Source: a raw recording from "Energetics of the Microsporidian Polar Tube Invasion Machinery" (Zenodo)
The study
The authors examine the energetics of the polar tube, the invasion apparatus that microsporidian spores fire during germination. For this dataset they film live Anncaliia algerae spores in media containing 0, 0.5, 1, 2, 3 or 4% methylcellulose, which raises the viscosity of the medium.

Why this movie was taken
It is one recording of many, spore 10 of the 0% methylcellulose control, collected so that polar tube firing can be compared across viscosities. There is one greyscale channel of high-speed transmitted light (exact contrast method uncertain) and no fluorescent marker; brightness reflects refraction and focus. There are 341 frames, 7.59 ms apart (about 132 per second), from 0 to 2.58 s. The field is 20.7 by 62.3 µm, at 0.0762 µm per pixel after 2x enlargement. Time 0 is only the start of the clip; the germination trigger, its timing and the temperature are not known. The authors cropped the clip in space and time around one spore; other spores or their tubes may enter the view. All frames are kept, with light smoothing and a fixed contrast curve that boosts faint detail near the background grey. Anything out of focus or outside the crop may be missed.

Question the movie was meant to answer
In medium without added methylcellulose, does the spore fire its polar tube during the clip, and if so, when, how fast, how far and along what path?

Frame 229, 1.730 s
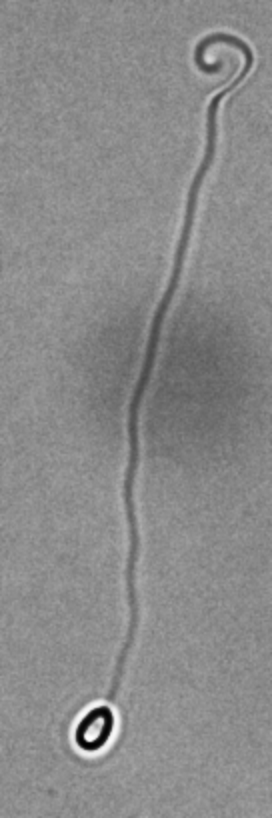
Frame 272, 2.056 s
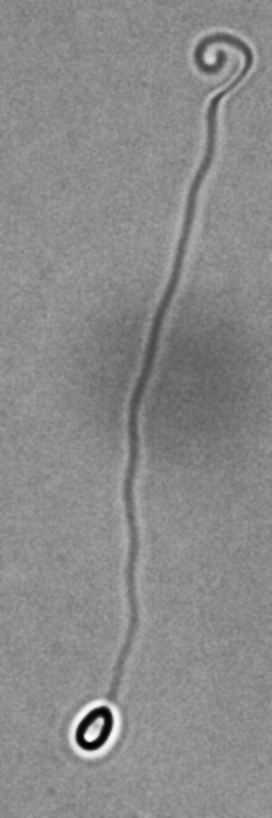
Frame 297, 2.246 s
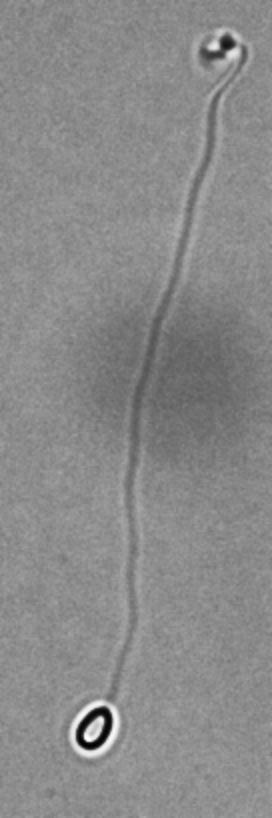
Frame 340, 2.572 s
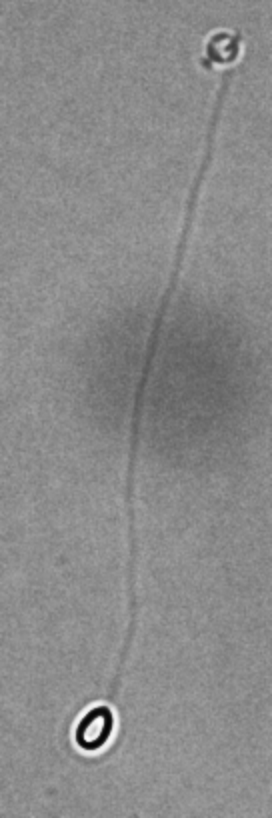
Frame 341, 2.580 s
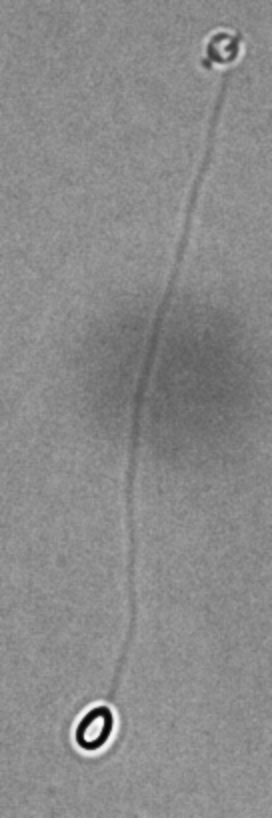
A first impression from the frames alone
The extended tube may act as a loaded elastic reservoir whose whole length narrows as cargo is released. Seen: the shaft stays dark and thick for about 1.3 s after fast extension. It then pales and thins at all levels within about 80 ms as the mass grows at the tip. No trailing edge sweeps outward from the spore, and the spore's rim and core hold steady. Known (PMC10468886): microsporidian tubes are about 0.1-0.2 µm wide and widen to about 0.6 µm around cargo. Inference: a 60 µm tube narrowing from 0.6 to 0.2 µm would give up about 15 µm³, enough to supply the whole 8-14 µm³ droplet. Most of the sporoplasm may therefore already sit in the tube during the pause, and recoil of the tube wall, as well as spore pressure, could push it out. This would also remove the puzzle of a droplet nearly as large as the spore without needing swelling. The shaft's true width is not resolved.

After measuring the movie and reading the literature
Loaded tube fades along its length nearly together
In three of three microsporidian spores filmed releasing their cargo with a traceable tube, the tube faded along the whole traced length within about 20 thousandths of a second, faster than cargo moving at firing speed could sweep through it; whether the tube narrows or just changes its contents was not resolved.

What cannot be tested comes first: true tube width, refractive index, wall tension and droplet volume are not measurable here. The elastic-reservoir mechanism is therefore a hypothesis.

What is seen: after firing, an Anncaliia algerae tube stays extended for over a second, then a mass appears at its tip. I tracked 45 µm of shaft and measured single-frame cross-profiles. Contrast is steady until about frame 291, then falls by more than half at every level. Sixteen of sixteen sub-segments reach half-loss within 2.4 frames, 18 ms. Fringe geometry and spore rim stay constant, so this is not refocusing. The same near-simultaneous fading occurs in spore 3, where two neighbouring spores stay unchanged, and in the lower shaft of spore 8: three of three complete releases that could be traced, all in 0% medium. There is no such step in the one spore without a droplet, and only slight loss in the one with a stalled droplet, whose trace was imperfect.

Several results go against the first reading. Narrowing is not resolved; only contrast falls. Fading is not perfectly simultaneous: except for the part nearest the spore, it starts earlier on the spore side and drifts tipward at about 1.3-2.1 mm/s in all three spores. The drift is small, close to the fit errors in spore 8, and may be altered by the display curve. It is 4-7 times faster than the firing speed in the source paper and has no sharp edge, so an ordinary plug fits poorly, but a fast smeared front is not excluded. The spore is not inert either: its interior brightens, half-way 18 ms after the shaft. Part of the earlier 'dark and thick' look is a focus change near 1.05 s. In spore 3 the spore is dragged about 3.5 µm toward the tube, consistent with tension or known shortening.

A filled, distended tube losing cross-section along its length is the reading I prefer, at about even odds. It agrees with cryo-tomography of another species and with A. algerae nuclei pausing inside the tube. Dense contents replaced by dilute fluid is a serious alternative. Whether the wall pushes or merely deflates when the tip opens is undecided. The volume claim used the 0.6 µm upper bound; cryo-tomography widths supply only about 1.2-1.5 µm³ (inference).

The passages read in the source paper do not report this; it proposes wall buckling or bubble formation for expulsion. Widening, emptying-related narrowing, shortening and 'recoil' are in print (PMC10931468). What remains new, within an open-access search, is the timing along single live tubes. Wall and cytoplasm labels filmed at this speed would separate width from content.

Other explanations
1. Sweep-out of dense cargo with a trailing edge from the spore. For: mid-shaft to tip drift of half-times in 3 of 3 (about 14 ms over 30 µm in the main movie; about 11 ms over 15 µm in spore 3; about 9 ms over 12 µm in spore 8, which relies on its artefact segment), implying 1.3-2.1 mm/s. Against: that is 4-7 times the 300 µm/s firing speed; local fading is as slow as or slower than the delay, so there is no sharp edge; the segments nearest the spore are not first; fading is sharper, not more smeared, toward the tip, unlike a dispersing front. Likelihood 0.2.
2. Content swap at fixed width, dense cytoplasm replaced by dilute fluid. Cannot be separated from narrowing by contrast; would also predict a front unless mixing is very fast. Likelihood 0.2, also as part-contributor.
3. Spore-driven push (wall buckling or bubble; the source paper's proposal). For: spore interior brightens in the main movie, and in spore 8 (167 to 185 by frames 196-198, starting about with the shaft, not fitted, later falling to 174 as the spore moves). Against as first mover: in the one movie fitted it lags the shaft by 18±2 ms, rim intact. Not measured in spore 3. It concerns the driver, and can coexist with narrowing.
4. Focus or tube-height change. Fringe geometry constant, neighbour spores constant in spore 3. Likelihood <0.05.
5. Passive deflation versus active recoil: not separable here.

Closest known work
Nearest: PMC10931468 (opened; V. necatrix, cryo-ET and 15 fps phase contrast). Same: tube wide when filled and narrow when empty, about four times the volume; stasis, then shortening after cargo emergence; 'mechanical recoil' mentioned, widening attributed to hydrodynamic pressure. Differs: static snapshots of many tubes, before/after order assumed. Left as new here: the timing of fading along single live tubes (3 spores).

PMC7526891 (opened; includes A. algerae): static phase, then cargo emergence; nuclei pause in the tube in 7 of 7; shortening after expulsion (A. algerae 3%; E. hellem 24%, distributed along the length). Length, not contrast or width. It cites Frixione 1992 for A. algerae shortening; that paper was not available and may describe tube appearance at expulsion.

PMC10381864 (opened): stretch from 100 to 600 nm; pause ascribed to delayed tip opening or a new force.

PMC10468886 (opened): elastic tube 0.1-0.2 µm, enlarging to 600 nm; elongates, then rapidly shortens.

PMC10942582 (opened): spore-side drivers of the second stage.

PMC10865828 (search abstract only): polaroplast transport through the tube.

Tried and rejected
- First centre-line trace was off the tube; redone and checked on overlays.
- Spore 8 upper shaft moved too much. Its first lower segment has a baseline artefact (post value near 0).
- Spore 11 trace left the tube in places.
- Droplet footprint was contaminated by the coiled hook: no volume balance.
- Main-movie shaft length 45.36 to 45.28 µm used fixed rows, so shortening is not measured.
- Could processing create the result? Centre-lines used 3-5 frame running means, but profiles came from single frames, so averaging did not synchronise them; segments of 2.8-5 µm cannot blur 45 µm into one event. The asinh display has an unknown scale: it compresses strong contrast and can delay half-times where contrast is strongest (tip side), so it may exaggerate the tipward drift or distort its size. Spore 3 is a digitally straightened strip. The image is a 2D projection: height changes are judged only from fringes and neighbours.
- My earlier statement of no spore-to-tip order was too broad; corrected.
- No tool calls remained for further tests.

